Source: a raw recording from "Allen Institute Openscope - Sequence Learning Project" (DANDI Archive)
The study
Head-fixed mice on a running wheel passively watch three 2 s natural movie clips (A, B, C) while a multi-plane two-photon microscope images four visual cortical areas at two depths each. Random-order sessions come before and after training with the fixed sequence A-B-C. The study asks whether cortical neurons come to predict a learned sequence, and whether this is common to several areas.

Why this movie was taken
It is one of many recordings, not chosen for its content; it may be uneventful. Awake female mouse 686385 (158 days; Cux2-CreERT2;Camk2a-tTA;Ai93), anteromedial visual cortex (AM), 175 µm deep, 42 min into a training session with no earlier one on record; repeats 416-426 of 500. GCaMP6f in upper-layer excitatory neurons brightens when a cell fires. Left: fluorescence, fixed contrast. Right: same field as dF/F against each pixel's median in this clip, 0% (black) to +82% (white), so steady brightness does not show. Flickering speckle is noise. 142 frames over 59.26 s, about 0.42 s apart, each averaging 4 raw frames; motion-corrected, smoothed; 1.21 µm pixels. C is on at the start; A begins at 0.8 s, B at 2.8 s, C at 4.8 s, repeating every 6 s without gaps. Recorded running speed is 0 throughout.

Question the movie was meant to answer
Which cells, if any, change in brightness, when, and does the timing relate to the clips?

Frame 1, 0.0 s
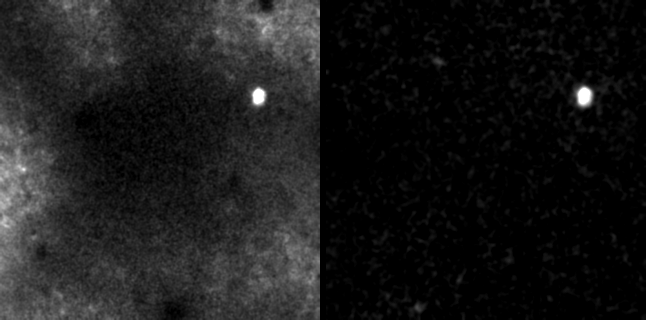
Layer 2/3 excitatory neurons in mouse AM, a higher visual area, are being filmed through their calcium. Spikes open voltage-gated channels, calcium enters the soma, and GCaMP6f binds it and brightens; the signal then decays over several hundred milliseconds or longer as calcium is pumped out and the indicator releases it. These cells combine input from primary visual cortex, other cortical areas and thalamus under local inhibition, and in other studies upper-layer firing is typically sparse. After more than 400 repeats of A-B-C, the question is whether any cell fires at a fixed point in the sequence, driven by a clip or perhaps anticipating the next.

At this moment one neuron is strongly active: a single compact, soma-sized body is saturated in fluorescence and also in dF/F, so it is well above its own median and not merely rich in indicator. Clip C has been on for about 1.2 s, but the rise came before the recording, so its trigger is unknown. Two faint soma-sized spots elsewhere are only slightly above the noise. The uneven background is probably densely labelled neuropil, dimmed in the centre perhaps by an overlying vessel or weaker expression. Recurrence in later cycles would test whether this activity is tied to the clips or spontaneous.

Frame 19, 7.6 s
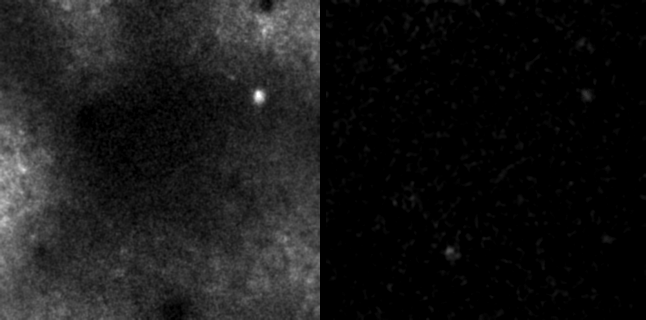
The same AM neuron fell quiet and then fired strongly again, and a scattered group of other cells fired together in between. At 2.1 s, 1.3 s into clip A, at least five soma-sized bodies spread across the field light up in the same frame, two of them strongly; by 2.5 s only one or two are still faintly raised. So brief a rise suggests a few spikes in each cell, arriving almost synchronously. It could be a response to A or a spontaneous population event; one occurrence cannot separate them.

The first neuron's calcium declined through A and was still low 0.6 s into B (3.4 s), then saturated by 3.8 s, so its new burst began 0.6 to 1.0 s into B. Thin processes radiating from the soma brightened at 3.8 and 4.2 s. They are probably its dendrites, filled with calcium as spikes back-propagate and open voltage-gated channels. They were lost by 4.6 s while the soma stayed saturated to about 5 s, as expected if thin dendrites, with more membrane per volume, clear calcium faster. The soma then decayed through C, nearly reaching its median 0.8 s into the next A. It remains bright in raw fluorescence, so it probably also has high resting indicator signal.

The first transient fits a B-related response only loosely: it reached a similar level about 5 s earlier, not 6 s. At 7.6 s another soma is weakly raised, 0.8 s into A.

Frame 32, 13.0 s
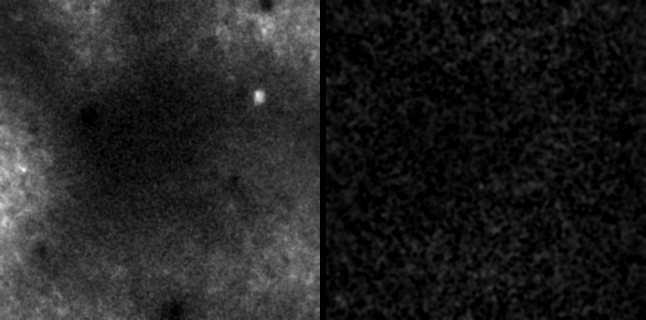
The strongly active neuron skips this cycle: it stays near its median through B (8.8 to 10.8 s) and C, so its earlier burst was not a reliable B response. Its persistent raw brightness supports high resting indicator signal.

Other cells now fire briefly in turn. Two somata near each other brighten together 1.3 s into B (10.1 s), hardly raised 0.4 s earlier. One peaks there and is gone by 10.9 s; the other goes on to saturate at 10.5 and 10.9 s, across the switch to C, and is fading by 11.3 s, so it probably fired more spikes, starting before C appeared. At 10.9 s, 0.1 s into C, two further somata flash strongly and another weakly, each for one frame. A more distant cell follows at 11.3 s and is still raised at 12.2 s, joined at 11.8 s by a cell at the field's edge and another soma. This handover from late B through C could reflect different clip preferences, but none of these cells clearly fired in the previous cycle, so sparse, unreliable or spontaneous firing fits as well.

The soma that was faint at 7.6 s stays weakly raised to 8.0 s, 1.2 s into A. At 13.0 s the field is a little brighter overall, which raises the noise, but the tissue has not moved sideways, so the lack of bright somata there is probably real.

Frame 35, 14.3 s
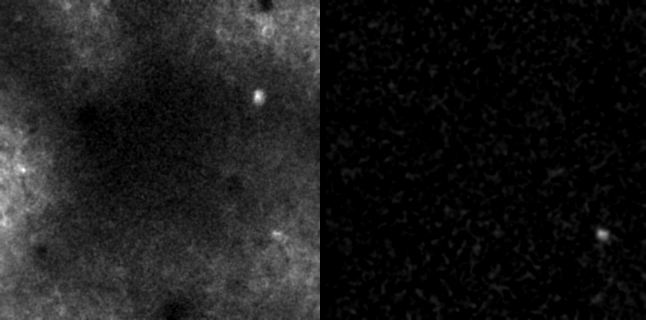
One neuron begins firing early in clip A while the rest of the field stays nearly quiet. Its soma is indistinguishable from background 0.2 s after A's onset, stands well above its median by 13.4 s (0.6 s into A), and holds most of that level through 14.3 s. A GCaMP6f transient from one brief burst would usually have fallen noticeably over 0.9 s, so the cell probably keeps spiking, with new calcium entry offsetting clearance.

The timing suits a visually driven response to A, but this cell was not active at the same point in the two previous A clips, so it is not a reliable response. Spontaneous firing remains possible. A fainter repeat is more suggestive: the soma that was weakly raised 0.8 to 1.2 s into the previous A is faintly raised again at 13.9 s, 1.1 s into this one, though it barely clears the background.

The originally active neuron remains bright in raw fluorescence but at its median in dF/F, consistent with high resting signal rather than renewed firing.

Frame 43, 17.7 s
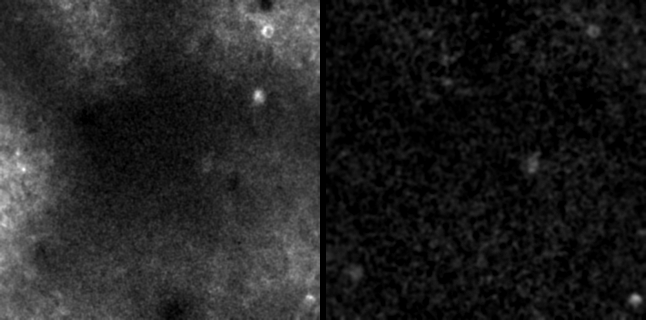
Firing stops in the clip-A neuron, and about 1 s into clip C several other neurons become active together. The A neuron's calcium signal drops clearly between 14.3 and 14.7 s, just before B begins, and is lost in the noise by 15.1 s. Such a quick fall once spiking ends supports the earlier view that continued spikes sustained its plateau.

B brings one faint soma at 16.0 s, weaker by 16.4 s, and at most a trace in the cell that peaked 1.3 s into the previous B. A different soma flashes for one frame just as C begins (16.8 s). Then a cell at the field's edge begins to rise 0.4 s into C and is clearly brighter at 17.7 s. By then a soma in the dim centre and a ring-shaped soma, its nucleus probably free of indicator, have also brightened, with a few fainter ones. The neuron that spanned the previous B-to-C switch does not fire.

The background rises everywhere at 17.7 s, perhaps from shared input activating axons and dendrites in the neuropil, but it rose as much at about 5 s and 13 s without such a group of cells, so slow brightness or focus changes could explain it. C may have driven the somata, but a spontaneous population event or brief arousal fits equally well; one cycle cannot show clip-locking.

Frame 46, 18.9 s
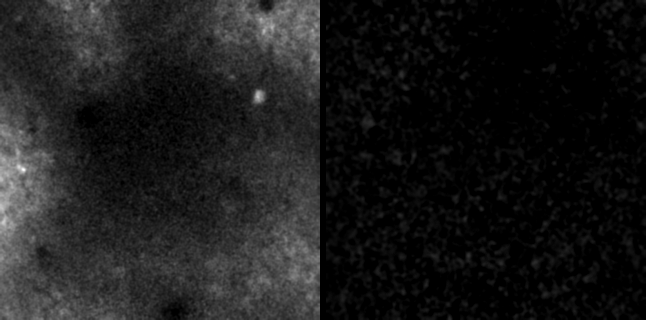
The group of neurons active during C falls silent before the clip ends, with cells dropping out at different times. The edge cell and the ring-shaped soma are no longer distinct in dF/F by 18.1 s (1.3 s into C), while the central soma persists and then fades to a trace by 18.5 s. Brief firing followed by GCaMP6f decay explains this; the tissue does not shift sideways, so motion is not the cause.

A different soma near the ring-shaped cell brightens at 18.1 s, and two more, well apart, at 18.5 s. Each stands out in only one frame, so they are tentative, but they suggest loosely staggered firing rather than one synchronous burst.

By 18.9 s, 0.1 s into A, no soma is clearly active, too early to judge a response to A. The neuropil has also dimmed, especially around the ring-shaped cell, consistent with shared input subsiding, although the uneven drop could include a focus shift. No cell shows a clear build-up before A.

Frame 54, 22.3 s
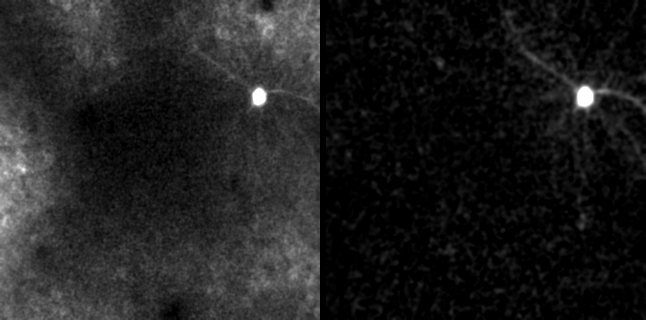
The originally active neuron fires another strong burst during B, after skipping two cycles. Its soma is still at its median 0.6 s into B (21.4 s), raised by 21.9 s and saturated by 22.3 s. Such a steep second step probably reflects a burst adding calcium faster than it is cleared. Its dendrites are faintly raised at 21.9 s, then two main ones and several branches light up at 22.3 s, as at 3.8 s, consistent with spikes back-propagating through the arbor.

The cell has now fired in two of the four B clips filmed, and both bursts began at about the same point, 0.6 to 1.1 s into B. B may bias it to fire without reliably driving it, though two bursts are too few to exclude coincidence.

Clip A also brings firing elsewhere. A distant neuron, a possible trace at 18.9 s, flashes strongly at 19.3 s, 0.5 s into A, and is gone by 20.2 s. At 19.8 s, 1.0 s into A, the soma that was weakly raised at 7.6 s and faintly at 13.9 s becomes clearly bright, then fades. It has now been raised at nearly the same point in three successive A clips, 0.8 to 1.2 s in, which suggests a weak response to A rather than chance firing.

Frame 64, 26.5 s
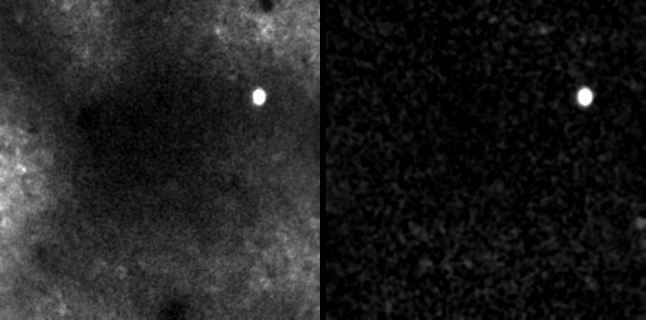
The originally active neuron spikes in at least two bouts across the B-to-C switch, then stops and recovers. Its dendritic calcium, bright at 22.3 s, falls almost to background at 22.7 s, returns at 23.1 s (0.3 s into C) and is strongest at 23.5 s, with more branches standing out. The thin branches can therefore clear most of their calcium within about 0.4 s, and the second rise needs fresh calcium entry, probably further back-propagating spikes, although dendritic inputs could add. The branches are nearly lost by 24.4 s. The soma remains saturated at 26.5 s, but its bright area shrinks steadily, as expected if a large calcium load clears slowly without strong new spiking. Because the burst spans two clips, it is not a response confined to B.

Another neuron repeats itself. The soma that saturated across the previous-but-one B-to-C switch (10.5 to 10.9 s) is faint at 22.3 s, saturated at 22.7 s, 1.9 s into B, and fading through 23.5 s. Its rise again begins before C. A fainter soma seen just after that earlier switch also returns at 23.1 s, beside another weak one. Matching phases in two of four cycles suggest that late B drives them, unreliably, or that they anticipate C.

At 24.0 s an edge cell and two other somata light up, 1.2 s into C; the same three were active together during C at 11.8 to 12.2 s. The edge cell persists into A, until 25.6 s.

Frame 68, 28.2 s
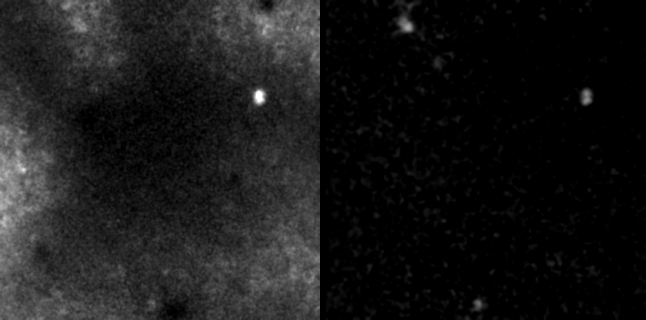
The originally active neuron lets this B clip pass without a new burst and keeps clearing calcium. Its soma is still saturated 0.1 s into B, below saturation in dF/F by 27.7 s and much weaker by 28.2 s (1.4 s in), with no dendrites lighting up. Its last burst had begun by 1.1 s into B, so it has fired strongly in two of the five B clips so far, which weakens the case for a B drive. The background also dims over the last two frames, so a small focus shift may exaggerate the final fall.

Other neurons fire briefly and in turn. Near one edge a soma appears by 26.9 s and is gone by 27.3 s, when a cell at the opposite edge, one of the group that flashed together in A at 2.1 s, peaks after a faint start. As it fades a neighbour rises, brightest at 28.2 s, 1.4 s into B. This neighbour is the soma that peaked 1.3 s into B at 10.1 s, with only traces in the two B clips between. A repeat at the same phase points to a weak, unreliable response to B. The earliest cells, active 0.1 s into B, are almost too early for a B response and could reflect late-A firing or spontaneous activity.

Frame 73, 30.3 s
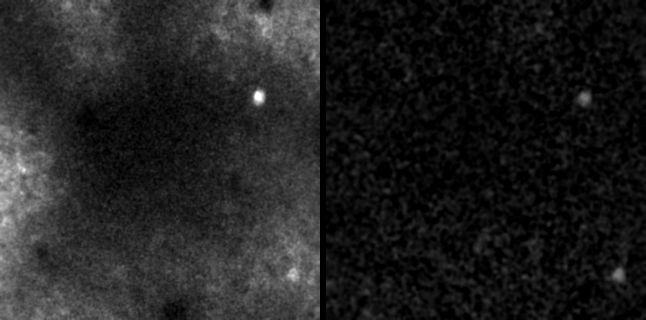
One neuron fires in a burst that straddles the B-to-C switch, starting before C appears, and it is the same cell that did so at 10.5 and 22.7 s. Its soma is barely detectable 1.4 s into B, distinct at 28.6 s and saturated at 29.0 s, 0.2 s into C, just as the neighbour that peaked at 28.2 s fades. Because the rise precedes C, C cannot have started it. With three of five B clips now giving a burst that begins 1.3 to 1.9 s into B, a fixed link to the sequence is much likelier than spontaneous firing; in a fixed order, a late response to B and anticipation of C look alike.

The signal falls to a trace by 29.4 s and is lost by 29.8 s, as expected from rapid calcium clearance once spiking stops.

At 29.0 s two faint bodies also appear, and one is the weak soma that lit just after the switch at 10.9 and 23.1 s. The two cells have so far fired in the same cycles, so they may share an input or a common gain. A distant soma brightens by 30.3 s, more scattered activity. The originally active neuron settles to a modest residue; its slight dip and recovery follow the local background, so they are not a new burst.

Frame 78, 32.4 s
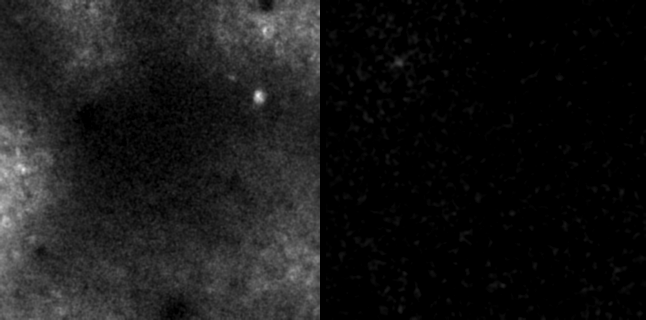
The network enters clip A with little firing: one neuron gives a short transient, and the activity left over from C dies away. The distant soma that was bright at 30.3 s is gone by 30.7 s, just before A begins, so its activity was probably only a brief burst. The originally active neuron finishes clearing calcium, fading through A's onset close to its median by 31.9 s with no new burst.

A ring-shaped soma then stands out 0.7 s into A, weakens by 31.9 s and is lost by 32.4 s. Its dim centre probably marks a nucleus without indicator. The delay is compatible with a response to A, but the same cell was active about 1 s into C at 17.7 s, so its firing is not specific to A. The soma that was raised about 1 s into A in three earlier cycles is faintly raised again at 31.5 s, at the limit of detection; it was silent in the A clip before.

By 32.4 s, dF/F has dropped across most of the field, more on the ring cell's side. Quieter neuropil could contribute, but such an uneven fall may reflect a small focus shift, which would also hide weak transients and hasten the ring cell's apparent loss.

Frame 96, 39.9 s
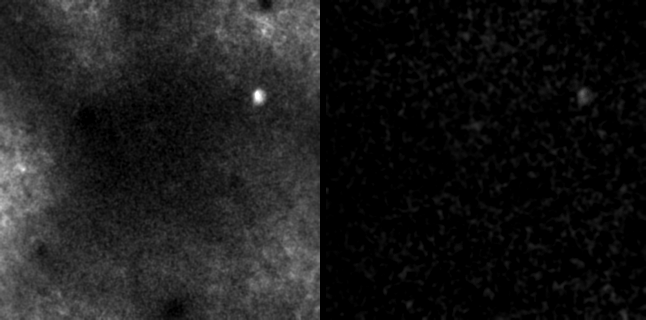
The originally active neuron fires a fresh burst late in clip A, before B appears. Its soma is still at its median 1.4 s into A (38.2 s), then saturated with lit dendrites at 38.7 s, about 0.1 s before B's onset. B therefore cannot have started this burst, which weakens the case for a B drive. Anticipation of B is possible, but the two earlier bursts began 0.6 to 1.1 s after B's onset and most cycles brought none, so irregular or spontaneous bursting fits better.

By 39.1 s the branches are nearly lost, and by 39.9 s the soma is only modestly above its median. After the two earlier bursts it stayed saturated longer, so this one probably had fewer spikes and a smaller calcium load to clear.

Before this, the B clip brings several other somata in single frames: one just before its onset at 32.8 s, two faint neighbours 0.8 s in, and three more at 34.0 s. The neuron that straddled the B-to-C switch at 10.5, 22.7 and 28.6 s gives only a weak rise at 34.5 s, 1.7 s into B, at its usual phase. From 35.7 s until the burst the field is silent. Low brightness across the field from about 34.5 s could partly reflect focus and hide weak events.

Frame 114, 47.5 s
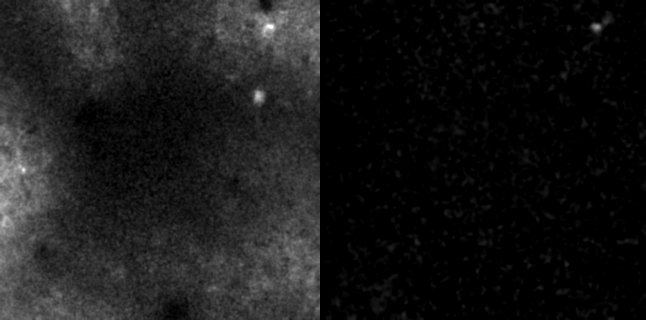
Firing passes among scattered neurons, while the originally active cell finishes clearing calcium and stays quiet. That cell is at its median by 41.6 s and shows no new burst in this B clip, which further weakens the case for a B drive.

An edge cell lights up late in C (42.4 s) and is saturated 0.1 s into A, with a fainter distant soma; both also fired together late in C at 12.2 and 24.0 s, so they may share input, though not in every cycle. In A another soma flashes at 43.3 s, and a ring-shaped soma becomes strongly active at 43.7 and 44.1 s, 0.9 to 1.3 s in. It is the cell seen 0.7 s into A at 31.5 s, but it also fired in C at 17.7 s and not in most A clips. The soma that repeatedly rises about 1 s into A does so again at 43.7 s, clearly; it has now been raised in five of eight A clips, fitting an unreliable response to A.

During B a different soma, faint at 45.0 s, is saturated by 45.4 to 45.8 s, 0.6 to 1.0 s in, fades at 46.2 s and is gone by 47.1 s: one strong burst with no earlier match. The soma that peaked in B at 10.1 and 28.2 s is weakly raised at 46.2 s, 1.4 s in. The late-B neuron stays silent at this switch and the one before. At 47.5 s a compact body touching the ring cell brightens; it is probably a neighbour.

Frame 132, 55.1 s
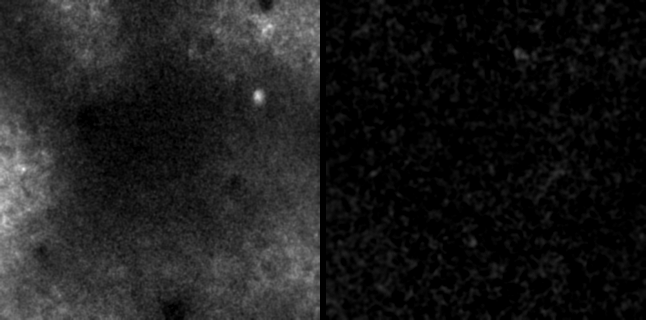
One neuron gives a strong, brief burst late in B: it is the cell that straddled the B-to-C switch at 10.5, 22.7 and 28.6 s. Its soma is indistinguishable from background 1.3 s into B (52.1 s), saturated in dF/F at 52.5 s (1.7 s in) and 53.0 s, weak by 53.4 s and gone by 53.8 s. Firing began before C, so C cannot have triggered it. Strong bursts have now come at this phase in four of nine B clips, plus a weak rise at 34.5 s. That is far more regular than spontaneous firing, so it is probably a late response to B that fails in many cycles; anticipation of C would look the same here. The weak soma that lit just after the switch in those same cycles returns at 53.0 s, again with it. Its calcium appears 0.1 to 0.3 s into C, early for a response to C, so it may also be driven by the end of B.

The persistently bright, originally active neuron stays at its dF/F median with no dendrites lit, so B again failed to drive it.

Elsewhere, two somata flash in C at 48.3 s and several in A at 50.4 s, and the soma that favours about 1 s into A is barely raised at 50.0 s. The compact body beside the ring cell fires more strongly at 54.2 and 54.6 s, late in C, having fired 0.7 s into C in the previous cycle. A weak soma appears at 55.1 s, too faint to call a response to A.

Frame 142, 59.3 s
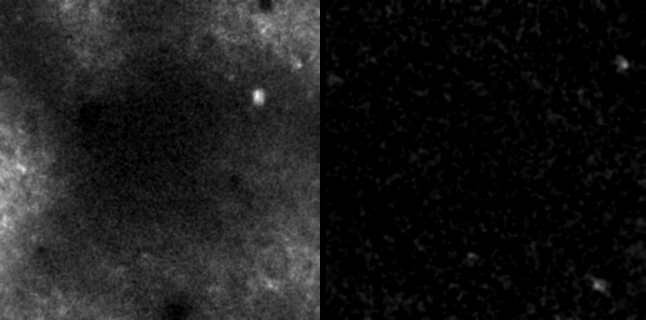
Firing passes between several neurons as B gives way to C, after a quiet clip A. An edge cell, absent 1.9 s into A (56.7 s), is saturated in dF/F 0.4 s into B (57.2 s), still bright at 58.0 s, and gone by 58.8 s. It probably kept spiking through much of B before clearing its calcium; it was silent in earlier B clips, so this is no reliable B response. As it fades another soma lights up 1.6 s into B and is gone by 59.3 s, when two others are moderately raised, 0.5 s into C; one of these also fired late in A at 50.4 s. Field-wide low dF/F during A may have hidden weak transients.

The originally active neuron rises slightly and briefly at 58.8 s, as C begins, with no dendrites lit. Its three strong bursts after the opening one began around late A or early B, yet most of the ten cycles had none, so irregular bursting fits it best.

Other cells do follow the sequence. The late-B neuron and its post-switch partner stay silent this time, as they have in several cycles, but the late-B cell's five rises out of ten all began 1.3 to 1.9 s into B. Another soma rose 0.9 to 1.4 s into three B clips, and one was raised 0.7 to 1.2 s into six of ten A clips. This is sparse, clip-locked firing that fails on many repeats, on a background of irregular activity. No cell builds up in a way that only anticipation would explain.

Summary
Layer 2/3 excitatory neurons in AM combine visual and other cortical input under local inhibition. Spikes admit calcium, GCaMP6f brightens, and the signal fades as calcium is cleared. Over ten A-B-C cycles firing was sparse, but some of it kept to fixed points in the sequence. One irregular neuron dominated by brightness: already active at 0 s, it burst again by 3.8 s, from 21.9 s and by 38.7 s, filling soma and dendrites with calcium. The branches cleared within a second of the last spikes; the soma stayed saturated until about 27 s after the largest burst and neared its median by 31.9 s. It stayed bright in raw fluorescence between bursts, probably from high resting indicator signal.

Weaker cells were more regular. One fired strongly across the B-to-C switch at 10.5, 22.7, 28.6 and 52.5 s, and weakly at 34.5 s. A faint soma lit just after the switch in the four strong cycles. Others favoured mid-B or about 1 s into A. Most remaining cells fired without a fixed phase, singly or in loose groups such as at 2.1 and 17.7 s.

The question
Some cells are locked to the clips, unreliably. The late-B cell's rises began 1.3 to 1.9 s into B, in five of ten cycles. Its partner appeared 0.1 to 0.3 s into C in four. A third cell rose 0.9 to 1.4 s into B in three cycles, with traces in two more, and a fourth 0.7 to 1.2 s into A in six, three of them faint. Shuffling the timing of each cycle matched each repeat less than once in a thousand tries. The dominant neuron showed no such locking: two bursts began 0.6 to 1.1 s into B, but the third began before B.

In this fixed order, a late-B response and anticipation of C look alike. Other recordings of the same field help. Three days later, in A-B-C order and mostly running, cells at the matching positions fired late in B and in mid-B in nearly every cycle, and in A in all or nearly all. Seven days after that, in random order, the late-B and mid-B cells fired in all seven B clips and the A cell in all six A clips, whatever came before or after. This points to drive by clip content rather than learned prediction. The post-switch cell also followed B there, not C.

Missing responses need not mean silence: in this mouse line most single spikes go undetected under population-imaging conditions (PMC8060029).

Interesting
1. The late-B cell and its post-switch partner fired strongly in the same four cycles and failed together in the other six. Shared input or a fluctuating common gain could gate both. Moderately sure of the coincidence, unsure of the cause. Visual cortical neurons elsewhere respond to movies in precisely timed but stochastic episodes (PMC8397750). The mouse sat still here, yet the late-B cell was also reliable in the random session while the mouse was still, so running alone does not explain it. Test against pupil size and the other imaged areas.

2. The dominant neuron has high resting fluorescence, a filled rather than ring-shaped soma, slow recovery and no lock to the clips. It could be strongly expressing, with indicator in its nucleus, which is linked to abnormal calcium dynamics in other preparations (PMC9699699); genuine burstiness is also possible. Fairly sure it is unusual, unsure why. Test with a nuclear marker and targeted recording.

3. Its dendrites lit up around strong bursts and could lose most of their signal within one 0.4 s frame, then relight, as between 22.3 and 23.5 s. Back-propagating spikes probably invaded the arbor in at least two bouts, although dendritic spikes could contribute. Fairly sure of the calcium, unsure of its source. Test with faster dendritic imaging plus somatic recording.

